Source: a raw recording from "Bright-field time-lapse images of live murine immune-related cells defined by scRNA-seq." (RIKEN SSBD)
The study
The depositors filmed single live mouse cells, then isolated each with an automated cell picker and profiled it by single-cell RNA sequencing, which gave its type. One set covers three cell lines (T cell, leukemia, hematopoietic progenitor); the other covers primary peripheral blood mononuclear cells (CD4+ T, CD8+ T and B cells).

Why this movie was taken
It is one of many recordings in a collection pairing live-cell images with sequencing-defined type, and was not chosen for any event. It shows one primary CD8+ T cell from the blood set; any other cell in view is of unknown type. Greyscale bright field, one focal plane, 20x objective; there is no fluorescent marker, and brightness is optical contrast that depends on focus. 30 frames, 1 min apart, 0 to 29 min. The field is 32 x 32 µm, enlarged 4x from 100 x 100 pixels (0.08 µm per pixel as shown), so fine detail is limited. The crop appears re-centred on the cell in each frame (inferred), so travel across the dish cannot be read. No treatment, stimulus or control is recorded; medium, temperature and substrate are unknown.

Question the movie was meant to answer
What do the shape and optical appearance of this cell look like over 29 min, and do they change?

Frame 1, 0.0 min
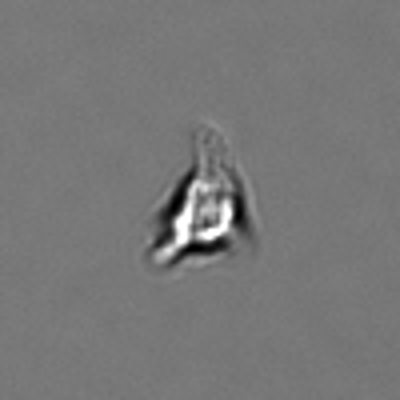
A single mouse CD8+ T cell, a blood lymphocyte, is being filmed alive before sequencing. Such a cell is mostly nucleus, wrapped in a thin shell of cytoplasm and an actin cortex. From other work, resting T cells in suspension are roughly round. When they polarise, Arp2/3-driven branched actin builds a thin lamellipodium at the leading edge (PMC7028084), while Rho signalling, acting partly through myosin II, helps extend and detach a rear stalk called the uropod (PMC2808253). The recording asks whether this unlabelled cell holds one shape or keeps remodelling it over 29 min, with no stimulus recorded.

The cell is already irregular and polarised rather than round, stretched to about 12 µm. At one end it carries a faint, finely textured protrusion that bends light little and so is probably thin: either an actin-rich lamella or a drawn-out tail. The strongly refracting body is thicker and probably houses the nucleus, though no nuclear border can be resolved. From the opposite side a narrow, brighter stalk projects, which could be a uropod or a thick new protrusion. The unlike ends suggest a living, motile cell, but one frame cannot show which end leads. Polarity also does not by itself establish that the cell has been activated by antigen.

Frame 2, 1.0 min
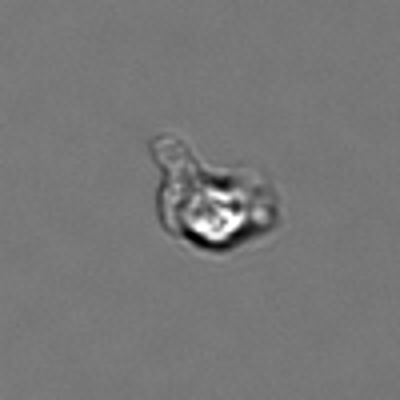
The T cell is travelling as it rebuilds its shape: against the faint fixed background texture it moves about 15 µm in this minute, leaving the thin protrusion behind. That protrusion now runs for about 8 µm along one flank of the body and ends in a blunt lobe on the trailing side. It is therefore more likely a tail or uropod being dragged after the body than the lamella its weak refraction would suggest. The refractile body has become more compact, as expected if the thick, probably nucleus-containing part is pulled or squeezed forward as the cortex changes shape.

The narrow stalk is gone from its earlier place, and a short, rounded knob sits on the side away from the lobe, toward the direction of travel. It could be the same stalk, shortened and swung round, or a new protrusion formed after the stalk retracted; one-minute sampling cannot separate these. The movement is fast for a T cell: naive cells in lymph nodes have a median near 6 µm/min (PMC10672806). Some carriage by the medium therefore cannot be excluded.

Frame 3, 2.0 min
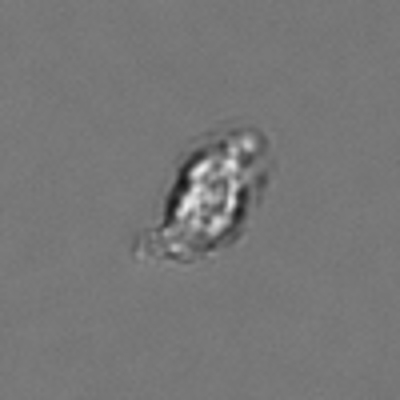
The T cell straightens and elongates, moving from a bent shape to a spindle about 15 µm from tip to tip. It has advanced about 12 µm, still away from the side that carried the blunt lobe, but its new long axis lies almost at right angles to that path. The blunt lobe is gone, and a thin, ragged, weakly refracting protrusion extends from one end. Either the cell turned as a whole and swung its tail sideways, or the lobe was retracted and a new protrusion grew. The small rounded knob has swung in the same sense to the other end, which favours some turning.

The thick, probably nucleus-containing body has lengthened into an oval, as expected if the soft nucleus deforms with the cortex around it. Its weaker, more mottled contrast could mean the body is flatter, but a focus change could do the same. With both tips lying across the direction of travel, neither can be called front or rear here: the cell keeps two unlike ends while losing the alignment between its shape and its movement.

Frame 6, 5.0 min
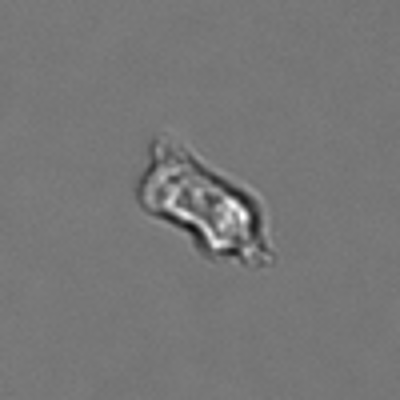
The T cell slows, remodels and then speeds up along the same heading, bringing its long axis back into line with its travel, roughly perpendicular to where it was three minutes ago. It advances only about 7 and then 9 µm/min while it shortens into a compact wedge, with one end refracting so strongly that it was probably thick or lifted off the substrate, and then bears small protrusions at both ends. By 5 min it is about 14 µm long again and has covered about 16 µm in a minute. Competing actin-driven protrusions, most of them withdrawn by cortical contraction, would explain the sequence, and movement is quicker once one axis wins.

The leading end at 5 min is the short ragged tip. The broad, smooth, weakly refracting lobe and the thin spike beside it trail, so they are probably rear material rather than a lamella. The body is indented on one flank, perhaps by local cortical tension or simply by bending.

The several knobs at 4 min argue against one persistent uropod: polarity appears to be rebuilt, although the direction of travel hardly changes.

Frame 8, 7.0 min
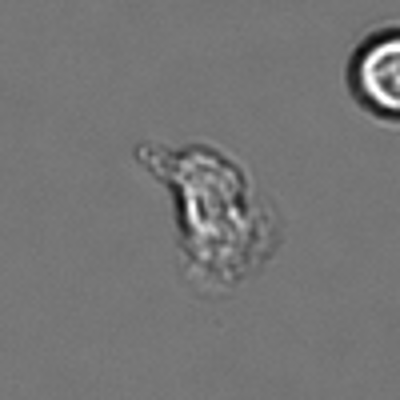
The T cell makes its fastest advance so far, about 20 and then 25 µm/min, while it contracts and then spreads its clearest front–rear layout. At 6 min the lobe is gone and the body is a compact, strongly refracting oval about 10 µm long, probably thickened by cortical contraction. Within the next minute it throws out a broad, faint, ruffled fan about 9 µm across on its leading side, as expected of branched actin pushing a thin lamella. The body's weaker, mottled contrast fits flattening, though a focus shift could contribute.

The thin spike seen at 5 min appears to persist through the contraction and is now a stalk about 4 µm long, directly behind the cell on its path. Its position makes it a probable uropod or a retraction fibre.

A round cell of unknown type comes into view without touching the T cell, as expected when the T cell moves this far. Activated human T cells on ICAM-1 vary between 0.5 and over 40 µm/min in a stop-and-go pattern (PMC3428288), so such bursts are plausible, though passive carriage may add to them.

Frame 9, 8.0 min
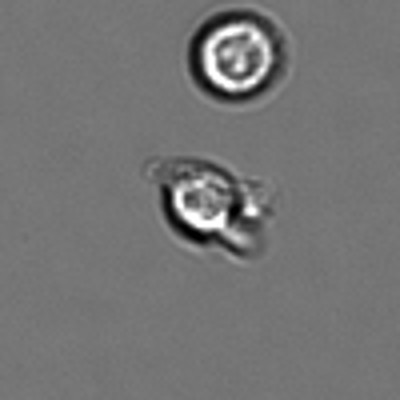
The T cell draws its body together while still moving about 17 µm in the minute, and the broad fan is replaced by separate, smaller protrusions. The body, probably holding the nucleus, is now a compact oval with a strong refractive rim, as expected if cortical contraction thickens it, though a focus shift could add to that. It has veered slightly, and its leading side bears a ragged projection with a bright spot and a smooth finger, both about 3 µm long. The fan's actin sheet may have partly collapsed, leaving these remnants, or new protrusions may have replaced it and steered the cell. The opposite stalk still trails but is shorter and fainter.

The round neighbour shifts about 13 µm relative to the T cell, still without contact. Against the fixed background the neighbour itself moves about 6 µm, so some drift of loose cells is likely, but it is too small and differently directed to account for the T cell's movement. The T cell is therefore probably crawling, with its protrusive side in front and its stalk behind.

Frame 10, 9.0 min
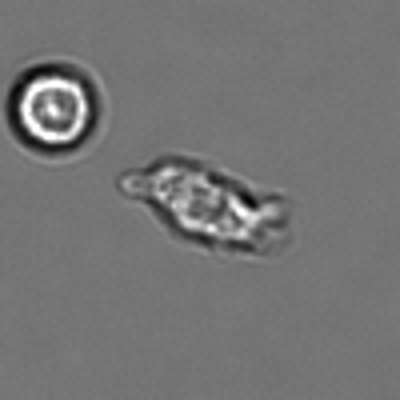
The T cell advances about 15 µm with its fringed tip in front and its knob directly behind, re-extending from a compact oval to a spindle about 15 µm long. This looks like another contraction–extension cycle, but the layout is kept rather than rebuilt. The body loses its strong rim and becomes mottled, while the round neighbour keeps its bright ring. A field-wide focus shift is therefore unlikely, and the T cell has probably flattened as cortical contraction relaxed and new protrusion stretched it.

The trailing end now carries a distinct, necked knob about 2.5 µm long. Its place exactly opposite the direction of travel makes a uropod, maintained since 7 min, the best reading. The leading end has exchanged its finger and bright spot for a short, forked tip with a faint fringe, probably thin lamella.

The neighbour falls behind by about 15 µm relative to the T cell. It moves about 8 µm itself, but mostly across the T cell's path, so its drift does not explain the T cell's progress. Crawling fringe-first is now the likeliest explanation.

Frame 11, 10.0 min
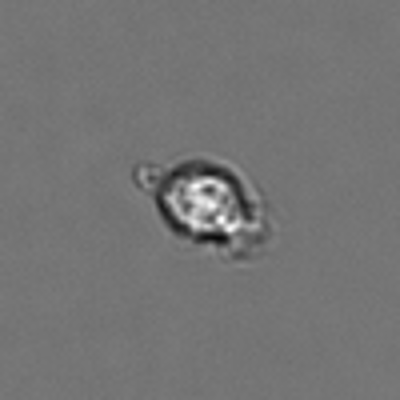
The T cell contracts again without slowing: it advances about 17 µm in the minute and keeps its front–rear layout. The probably nucleus-bearing body goes from a spindle to a near-round shape about 7 µm across, and the whole cell shortens from about 15 to 12 µm. Its dark rim returns, as expected if cortical myosin tension rounds and thickens it, although without the neighbour there is no check on focus.

The necked knob survives as a bulb about 2 µm wide behind the moving cell. It has now persisted through two rounds of contraction, supporting a stable uropod rather than a passing bleb. At the leading end, the forked tip has given way to a thin, uneven fringe hugging the body, probably a small lamella still being remodelled.

The cell was compact at 6, 8 and 10 min and longer or more spread at 7 and 9 min. That suggests repeated contraction and extension, but one-minute sampling cannot establish the period. The neighbour has left the field, as expected from the T cell's own advance.

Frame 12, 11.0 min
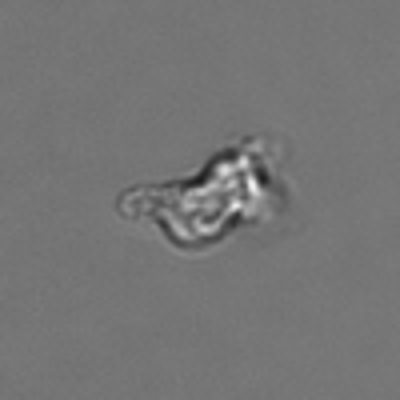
The T cell re-extends from its near-round state to about 14 µm and swings its front–rear axis by roughly 45°, keeping the same two kinds of end as it moves about 17 µm. The narrow necked bulb has become a broad-based, weakly refracting tail about 4 µm long that trails behind. This is probably the same uropod drawn out, perhaps because it stays attached while the body is pulled forward, although a new tail cannot be excluded.

The leading end has widened to about 7 µm, with a strongly refracting edge and thin, faint fringes beyond it. Actin assembly has probably spread sideways there, making a broader lamella. The body is dented on one flank and bulges on the other, so the cortex and soft nucleus are probably bending as the cell turns.

Extension at 7, 9 and 11 min prolongs the alternation, but faster cycles could be missed at this sampling. The cell keeps moving through both phases, so contraction here is not simply a stop.

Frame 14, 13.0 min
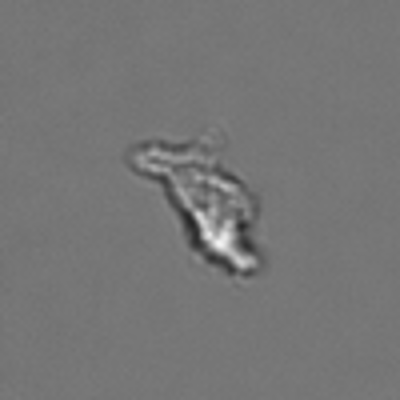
The T cell slows and swings off its path, then flattens and realigns with it. At 12 min it has moved only about 10 µm in the minute, and its knob-to-body axis lies far off the direction of travel. The body is a strongly refracting oval about 11 µm long with a broad dark rim. The knob at its old tail end stays finely textured, so a thickened or lifted body is likelier than defocus alone.

By 13 min the long axis has turned by roughly 90° and again lies along the path, and the cell has covered about 13 µm. The body is mottled and weakly refracting, as expected if it has flattened, and the cell is about 14 µm long. The end that leads narrows to a bright, thick tip, so it is probably the advancing front despite lacking a visible fringe. The broad end trails, with a blunt arm and a faint small lobe beside it. These are more likely rear material, perhaps the old knob swung round as the cell turned, than new protrusions at a front. I cannot trace the knob through the turn, so its persistence is unproven here.

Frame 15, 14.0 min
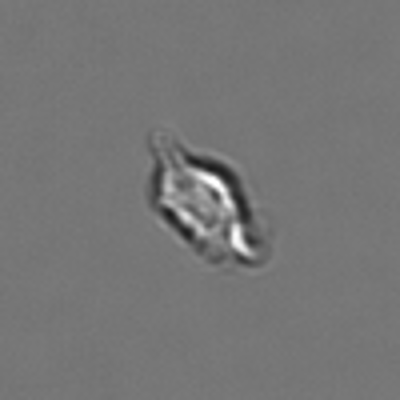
The T cell thickens its body without shortening or turning, and it remodels both ends while travelling about 15 µm along the axis it took up at 13 min. It stays about 14 µm long, but the mottled, probably nucleus-bearing body becomes a strongly rimmed oval about 6 µm wide. Cortical contraction gathering cytoplasm into the body would explain this, though a focus shift could strengthen the rim.

At the trailing end, the blunt arm is replaced by a faint, necked stalk about 3.5 µm long, tipped with a small bulb. It resembles the probable uropod of 9–10 min and lies directly behind the moving cell. The leading end has split into a bright, curved tip and a paler lobe beside it, with a faint fringe outside, perhaps new lamella.

The arm of 13 min has thus probably narrowed into this tail as the rear contracted. Whether the stalk is the old uropod or was formed anew from that arm cannot be traced.

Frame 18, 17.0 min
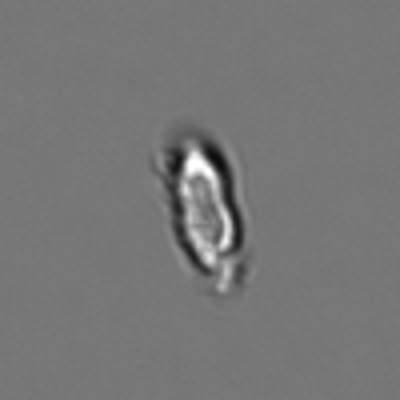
The T cell flattens, slows with its front partly lifted, then gathers into a narrow body and speeds up again without changing its general heading. At 15 min it is mottled and about 14 µm long, having moved about 14 µm. The necked knob trails and a thin, ragged fringe, probably lamella, lies at the other end.

By 16 min it has moved only about 8 µm more. The knob has broadened into a tapered tail. The leading end is blunt, with bright patches and blurred projections while the rest stays sharper, so it has probably risen out of the focal plane. A front with poorer contact would fit the slowing, but contact is not visible.

A minute later the cell has covered about 16 µm. The body is about 5 µm wide with a strong rim, as expected if cortical contraction squeezed it, though focus may contribute. The trailing end is a bright, thick tip beside a faint strand, perhaps a tail remnant. The leading end bears a short stalk, plausibly a narrowed 16 min projection. The steady heading argues against a reversal of polarity; instead, it shows that a stalk by itself does not mark a uropod.

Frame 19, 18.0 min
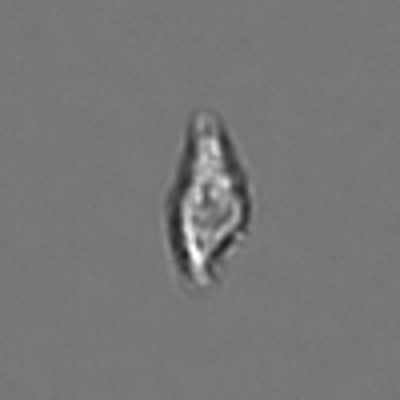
The T cell relaxes from its squeezed, thick form into a lozenge that tapers at both ends, without shortening, while it moves about 19 µm along its long axis. It stays about 14 µm long and its axis turns only slightly, while the probably nucleus-bearing middle widens from about 5 to 6 µm. The rim weakens and the interior becomes mottled, as expected if cortical tension fell and the cell flattened, though focus could contribute.

The thick, bright trailing tip has thinned into a finely textured taper about 5 µm long. Its place behind the moving body makes it a drawn-out tail rather than a new front, perhaps stretched because it stays attached. The faint strand beside it is gone. At the leading end, the separate stalk has given way to a narrow tip continuous with the body, with a small fringe on the adjacent flank, perhaps a ruffle or a stalk remnant.

The cell therefore keeps its direction with two tapered ends and no broad fan: at this resolution, fast movement does not require a visible wide lamella.

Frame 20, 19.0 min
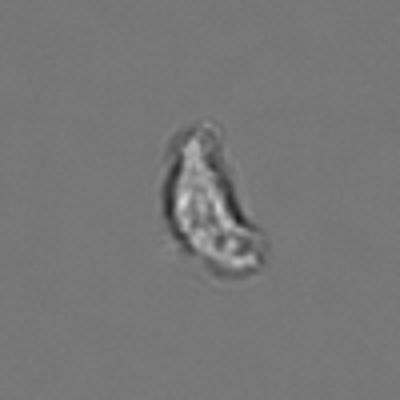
The T cell bends into a crescent and broadens its leading end, still moving about 19 µm in the minute. The end that was a narrow tip is now blunt, about 4 µm wide, and turned toward the flank that carried the small fringe. That fringe was therefore more likely a ruffle than a stalk remnant: actin assembly there probably grew into a new protrusion that could steer the cell, although stronger contraction along the concave flank could also bend it. Bright and dark spots inside the blunt end may be membrane folds or organelles.

The trailing taper has shortened to a point with a faint, rounded lobe about 2 µm across beside it, either a small uropod or a thin leftover flap. Tip to tip, the cell drops from about 14 to 12 µm, partly through bending, while its mottled body stays narrow.

The blunt end appears to descend from the fringed end of 15 min, so the same side has probably led throughout these minutes, even as its form changed from fringe to stalk to blunt lobe.

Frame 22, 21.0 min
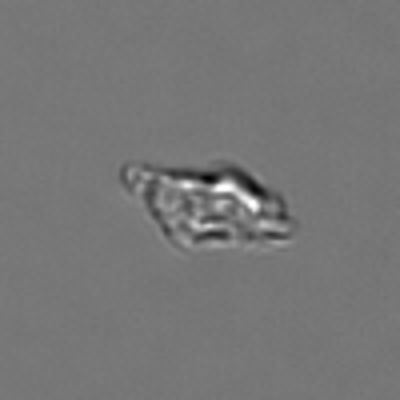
The T cell retracts into a compact, three-cornered form and then flattens out to about 15 µm, its axis turned by roughly 55°, while it travels about 14 and then 16 µm and its path bends with it. At 20 min the probably nucleus-bearing body is only about 5 µm across with a very strong rim, as expected if cortical contraction thickened it. Three unlike projections surround it: a trailing stalk about 3 µm long, a smooth, thin lobe about 4 µm wide, probably lamella or a bleb, and a blurred projection, probably lifted out of focus. The sharp lobe and stalk argue against simple defocus. The cell next moves toward the lobe's side, so of the competing protrusions the lobe probably set the new front.

By 21 min the body is mottled and about 7 µm wide, with one strongly refracting flank that is probably thick or folded and a thin opposite flank. The blurred projection may have settled into that thin flank, or been withdrawn. The stalk persists as a narrow knob directly behind the cell, plausibly continuing the tapered end of 19 min, which supports a uropod there. At the leading end two small projections replace the smooth lobe, so the front is again being remodelled while the rear is kept.

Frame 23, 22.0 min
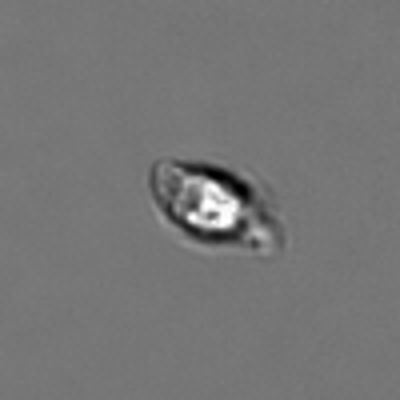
The T cell contracts again, shortening from about 15 to 12 µm with its long axis turning only slightly, and remodels both ends as it moves about 15 µm. The body goes from flat and mottled to a smooth oval about 6 µm wide with a heavy rim and a brilliant interior. Cortical contraction that rounds and thickens it into a stronger lens would explain this, though focus may add to it. The brightest part lies nearer the leading end, so the thickest region, perhaps nuclear, may have gathered there.

At the rear, the narrow knob is gone, replaced by a smooth, weakly refracting cap continuous with the body. The knob may have been drawn in, or a thin lobe or bleb may have swelled around it. At the leading end, the two projections have given way to one short, faint lobe about 3 µm long.

The cap looks as much like a front as a rear, but it trails, so the direction of the cell is kept while the knob that marked its rear is not. This uropod shape is therefore a changeable form of the rear rather than a fixed structure.

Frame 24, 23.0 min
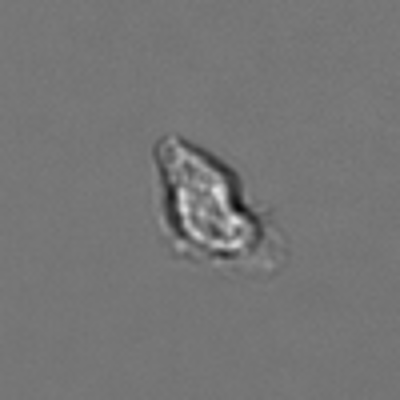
The T cell extends again and spreads a thin sheet from its leading end, moving about 14 µm toward it. The short, faint lobe of 22 min has given way to a very weakly refracting fringe, about 9 µm wide and reaching 2–3 µm past the body, as expected if branched actin is pushing out a broad lamella. Fringe included, the cell is about 14–15 µm long, and its axis has turned by roughly 20°.

The body's brilliant interior is now mottled and its rim thinner, so it has probably flattened as cortical tension fell. Its outline stays sharp, but a focus shift could contribute. A notch on one flank, just behind the fringed end, could be local cortical contraction or bending toward the new protrusion.

The smooth cap at the opposite end has narrowed to a blunt taper without a fringe, as expected of a tail being drawn in behind the moving body. Position on the path and appearance now agree that the fringed end is the front, although no distinct uropod knob has returned.

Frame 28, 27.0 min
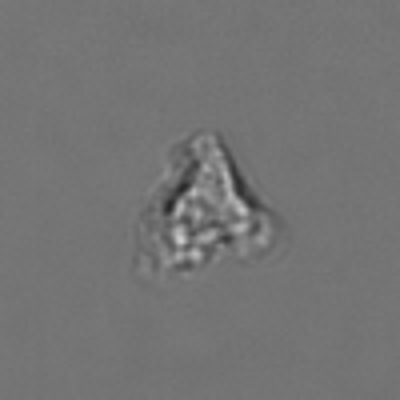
The T cell stops, rounds up and then restarts: it covers about 14 µm in the minute to 24 min, but only about 3 and then 1 µm in the next two, its only real pause. At 24 min the fringe has given way to a ragged projection, and a thick arm about 3 µm long has grown from one flank, while the pointed tail remains. At 25 min the tail and arm no longer stand out; the body is about 7 µm across with short protrusions mostly on one side. With its single front–rear axis lost to competing protrusions, the cell probably had no net push in any direction. Cortical contraction probably pulled the arms in.

At 26 min a smooth, thin lobe about 4 µm long, a small lamella or a bleb, emerges roughly opposite those protrusions. By 27 min the cell has moved about 9 µm toward the lobe's side and is a triangle with a tapered end and a faint, ruffled edge about 12 µm wide, the broadest thin edge so far. Actin assembly probably spread sideways there and restored a front. The bright patches may be membrane folds or organelles. The taper trails, but it cannot be traced through the rounded stage, so this rear may be new.

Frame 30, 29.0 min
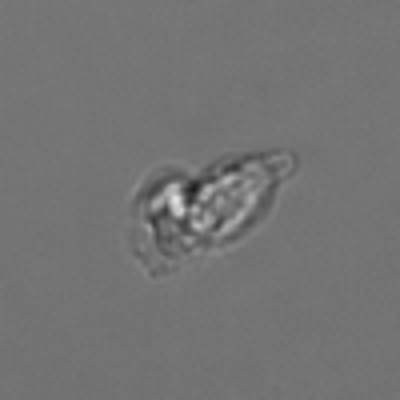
The T cell is under way again, moving about 14 and then 15 µm, while it withdraws its broad ruffled edge and rebuilds a wide front. At 28 min the leading side has narrowed to a taper with only a faint fringe. The trailing end is squared off, with a small knob at one corner and a blurred arm, probably lifted out of focus, at the other. The strong rim there fits cortical contraction and thickening at the rear.

By 29 min the cell is about 15 µm long, with a trailing necked knob about 2 µm wide, probably a uropod descended from the corner knob and perhaps from the 27 min taper. The leading end carries bright, probably folded material and a faint fringe, probably lamella. A deep notch separates it from the mottled, probably nucleus-bearing body, suggesting local contraction or bending.

Over 29 min the cell never settles into one shape, yet it covers about 400 µm of path on a nearly straight course, ending some 360 µm away. Its ends are rebuilt from minute to minute while its heading mostly persists, as expected of a crawling lymphocyte. Part of the movement may be shared drift, and activation is not established.

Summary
This CD8+ T cell remodels its shape throughout the recording while travelling. From other work, Arp2/3-driven actin assembly builds a thin front (PMC7028084), while Rho and myosin II act on the rear (PMC2808253); neither is imaged. Read against the faint fixed background texture, the cell moves about 14 µm/min on average, 400 µm of path and 360 µm net. The thin protrusion of 0–1 min trails, so it was probably a tail. The cell slows at 2–4 min while its axis lies across its path, then speeds to 25 µm/min and spreads a leading fan at 7 min. A necked knob trails at 9–10 min. The axis swings off the path at 12 min and realigns by 13 min. Stalks, tapers, knobs or a smooth cap then mark the rear in turn, without a reversal of travel. At 24–26 min the cell rounds up and almost stops (3, then 1 µm/min). It restarts from a lobe at 26 min that gives way to a wide ruffled edge at 27 min. At 29 min a knob trails a broad, faintly fringed end.

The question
The cell's shape and appearance clearly change. It is usually elongated, about 10–15 µm long, with thin protrusions or stalks around a thicker, probably nucleus-bearing body. The frames at 0, 8, 13, 21 and 29 min show five different shapes, though its spread area is largest in the last three minutes. A strong rim usually accompanies a smaller outline (8, 22 min) and mottled, weaker contrast a larger one (7, 15 min). Thickness probably explains much of this, since the round neighbour kept its bright ring at 9 min while the T cell's rim weakened. It is not the whole story: the rounded cell at 25–26 min is compact with only moderate contrast, and contrast falls late, so focus may contribute.

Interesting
1. The trailing stalk, taper or knob lies on average within about 16° of directly behind the cell, and the cell slows when its shape and path disagree (2–3, 12 min) or when polarity is lost (24–26 min). This supports active crawling with a rear uropod. The uropod reading is best at 9–10 and 21 min; the leading stalk at 17 min shows that a stalk alone is not proof. Live labelling of CD44 or ezrin, with faster imaging, would test it.

2. The speed is high: naive T cells in lymph nodes have a median near 6 µm/min (PMC10672806), although single T cells on ICAM-1 range from 0.5 to over 40 µm/min (PMC3428288). The neighbour itself moved 6–8 µm/min at 7–9 min, and a round T cell in a companion recording also drifts, so part of the travel may be passive. Yet the T cell moved 13–15 µm/min relative to its neighbour and nearly stopped when round. Uncropped frames with beads in the medium would separate crawling from drift, and the paired transcriptome could show migration or activation programmes.

3. The cell alternates between compact and extended states at 6–11 min while still moving. This could reflect pulses of cortical contraction, but no two-minute rhythm is established over the whole record, and one-minute sampling may alias faster cycles. Filming every few seconds, with a myosin reporter and with blebbistatin, would test it.

